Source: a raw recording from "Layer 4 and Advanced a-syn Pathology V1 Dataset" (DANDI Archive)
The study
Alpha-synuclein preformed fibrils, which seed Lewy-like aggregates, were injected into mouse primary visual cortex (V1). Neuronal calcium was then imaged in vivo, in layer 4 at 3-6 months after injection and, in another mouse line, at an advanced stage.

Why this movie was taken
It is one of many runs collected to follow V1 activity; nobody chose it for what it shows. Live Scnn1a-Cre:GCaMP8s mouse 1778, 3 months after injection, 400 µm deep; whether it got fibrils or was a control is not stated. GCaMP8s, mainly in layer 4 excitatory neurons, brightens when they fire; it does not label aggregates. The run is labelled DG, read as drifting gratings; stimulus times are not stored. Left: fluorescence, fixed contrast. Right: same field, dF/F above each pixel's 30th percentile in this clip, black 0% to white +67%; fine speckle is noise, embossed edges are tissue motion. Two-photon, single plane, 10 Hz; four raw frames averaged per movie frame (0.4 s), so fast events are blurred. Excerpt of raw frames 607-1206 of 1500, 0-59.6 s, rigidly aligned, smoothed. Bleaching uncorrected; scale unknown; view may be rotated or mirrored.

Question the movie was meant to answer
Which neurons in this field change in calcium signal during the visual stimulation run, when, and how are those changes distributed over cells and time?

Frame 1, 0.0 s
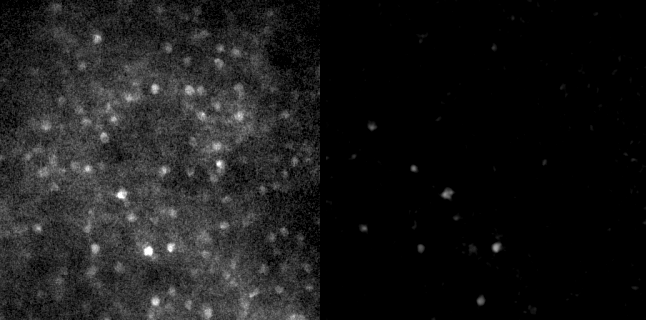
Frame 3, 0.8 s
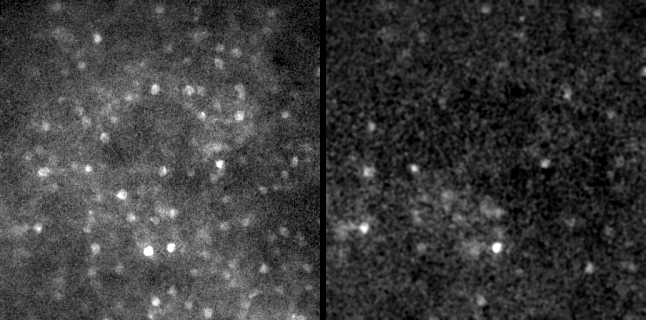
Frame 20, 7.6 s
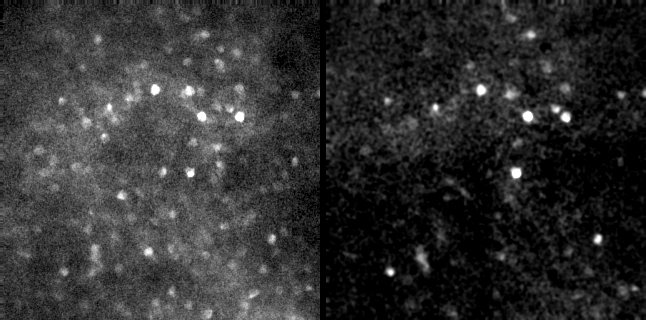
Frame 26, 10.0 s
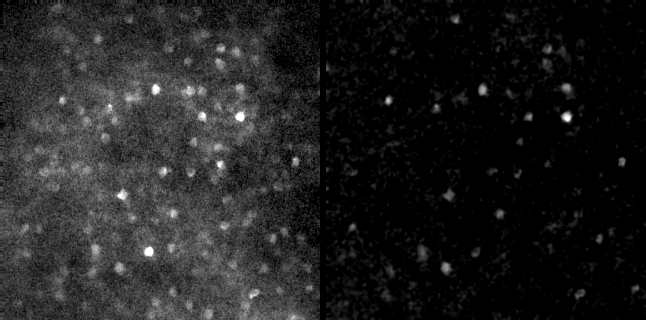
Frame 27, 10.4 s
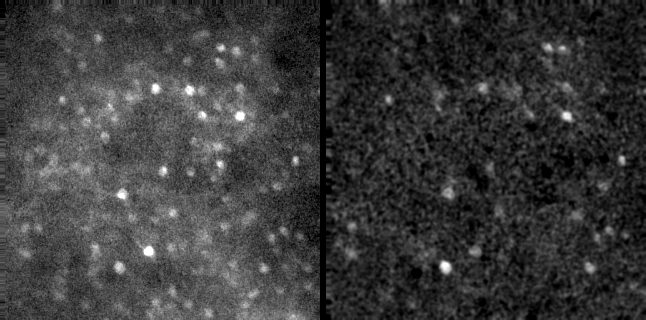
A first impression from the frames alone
Which neurons are active may repeat at a lag of about 24 s, or six of the 4 s neuropil cycles. Seen: the far marginal cell is strong from about 25 to 34 s and again from about 49 to 57 s. The arc-end cell is strong near 7.6-10.4 s, 28-34 s and 52-58 s. The two neighbouring somata are up near 11.2-13.6 s, 36.4-38 s and 57.6-59.6 s. The brightest cell with a central soma is up near 21 s and again at 46 s. The soma beside the brightest cell is up near 10.4 s and 34 s, and near 30.4 s and 54.4 s. Inference: a fixed block of about six 4 s conditions would give both the neuropil rhythm and cell-specific returns, and would separate evoked from spontaneous firing without stimulus times. Caution: the excerpt holds only two to three repeats, they were matched by eye on selected frames, and some cells do not fit (the strong responder of 24.0 s is also up at 28.4 and 44.0 s). A slow axial oscillation that returns the same cells to focus is the main rival.

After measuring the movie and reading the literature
Apparent 24-second repeat is probably slow focus wobble
In one of six recordings some cells look bright again about 24 seconds later, but this is two groups of cells trading brightness at irregular intervals along with the background between cells, which fits slow drift in focus (not directly measured) better than a repeating stimulus.

What cannot be tested comes first: there is no depth stack, second colour, stimulus log or treatment label, and only 600 of 1500 raw frames are in the clip. The cause below is inferred.

The first reader saw neurons in mouse visual cortex become bright again about 24 s later and suggested a block of six 4 s grating conditions. The return is present in this one movie: 35 of 134 somata exceed 0.3 autocorrelation at 24 s, and population similarity has a maximum of 0.148 there (p=0.004 over 15-30 s). Only 2 of the 7 cells named fit clearly. None of five other movies has the peak.

The pattern is two states trading places, not a sequence. The similarity matrix is a checkerboard, dwell times run from 7.2 to 15.2 s, and removing one component leaves 0.006 at 24 s. Forty-four somata follow that component strongly, 25 one way and 19 the other. Fast responses show no preference for six blocks over five, although the test would miss weak tuning.

The background between somata follows the same alternation, even more than 30 px from any strongly modulated soma (held-out r 0.70, highest control 0.33). Removing one background component cuts the 35 returning somata to 9-16, against at least 24 with shifted controls. Dark-spot contrast changes too. Slow axial movement explains this most simply, at about 70%.

Several results weaken that reading. In two other movies the background also predicts fast cell activity, so background can carry neuronal signal. With three background components, shifted controls also remove much of the peak, so that version is weak. Sharpness, cell width, centroid and registration shifts relate only weakly to the alternation, the peak survives without the large shifts, and the background has no clear 24 s maximum of its own. The floor changes found in all 44 modulated cells are nearly guaranteed by how the cells were chosen. One soma switches on abruptly, like a burst. Real ensemble or arousal switching keeps about 20%, a 24 s stimulus block about 5%.

Averaging and contrast would not create the alternation; rigid alignment leaves axial motion uncorrected, and the 60 s excerpt can make about 2.4 irregular cycles look regular. The nearest paper opened, PMC7318612, shows opposite signals from axial movement in V1 boutons, and warns that somata are usually less affected. I found no source paper. The practical message is limited to this recording: slow cell-specific returns here should not be read as evoked responses without a depth control.

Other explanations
1. Real slow alternation of ensembles or arousal state, with matching neuropil: about 20%, possibly mixed with focus. For: background signal also tracks fast activity in 2 movies, abrupt onset in one soma. Against: dark-spot contrast changes; background >30 px from modulated somata follows; in this movie it fails for the two largest fast components.

2. Six-condition 24 s block, or 12 directions in order so orientation returns after 24 s (the latter is my inference): about 5%. For: maximum exactly at 24.0 s and 4 s neuropil rhythm. Against: checkerboard with unequal dwell times, PC1 explains it, no fast excess at lag 6 over lag 5, 0 of 5 other movies. Limits: planted condition-locked transients in half the cells moved the 24 s value from 0.080 to 0.087, 0.119 and 0.172 at 0.5, 1 and 2 cell-SD, so weak tuning or randomised order is not excluded.

3. Chance spacing of slow irregular states: the 24 s figure itself may be this, under either of the first two causes; p=0.004 in one movie of six with a lag chosen by eye.

4. Processing. Four-frame averaging and 8-bit contrast do not create a 24 s alternation; rigid alignment cannot correct axial motion. Lateral residual 0.16-0.18 px, r -0.24 and -0.17 with PC1. The 60 s excerpt limits the count to about 2.4 cycles and could make irregular states look periodic. Together with anything else, about 5%.

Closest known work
PMC7318612 (opened by passages), the nearest: axial motion in awake mouse V1 during gratings makes boutons at different depths change in opposite directions over 60 s. Same: opposite signals from focus change. Differs: boutons, linked to running, z measured from a vessel dye; it says somata usually change little with a few microns, which counts against small z motion here. Left as new: nothing of biological substance, only an unmeasured probable example in layer 4 somata.
PMC5766587 (opened by passages): two anti-correlated neuronal groups at slow timescales in isolated mouse somatosensory cortex; slice electrodes, no focus issue. Supports rival 1 by analogy.
PMC8643497 (opened by passages): cortical two-photon imaging after striatal fibril seeding; searched passages mention no such repetition.
PMC9518861 (abstract only): two-channel motion-artefact correction, the control missing here.

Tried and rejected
Similarity of fast responses between all 4 s blocks: no preference for six blocks. Same-state comparison: lag-6 pairs 0.098 (n=8), other same-state 0.074 (n=32), different-state lag-6 0.162 (n=1); too few to judge and not against a weak lag-6 effect. Registration excursions (inferred from edge replication, about 4-8 s and 57-59 s) as cause: rejected, peak rises to 0.173 without them. Centroid, width and sharpness as focus markers: weak. Matching fields across movies: failed, so weights could not be transferred.

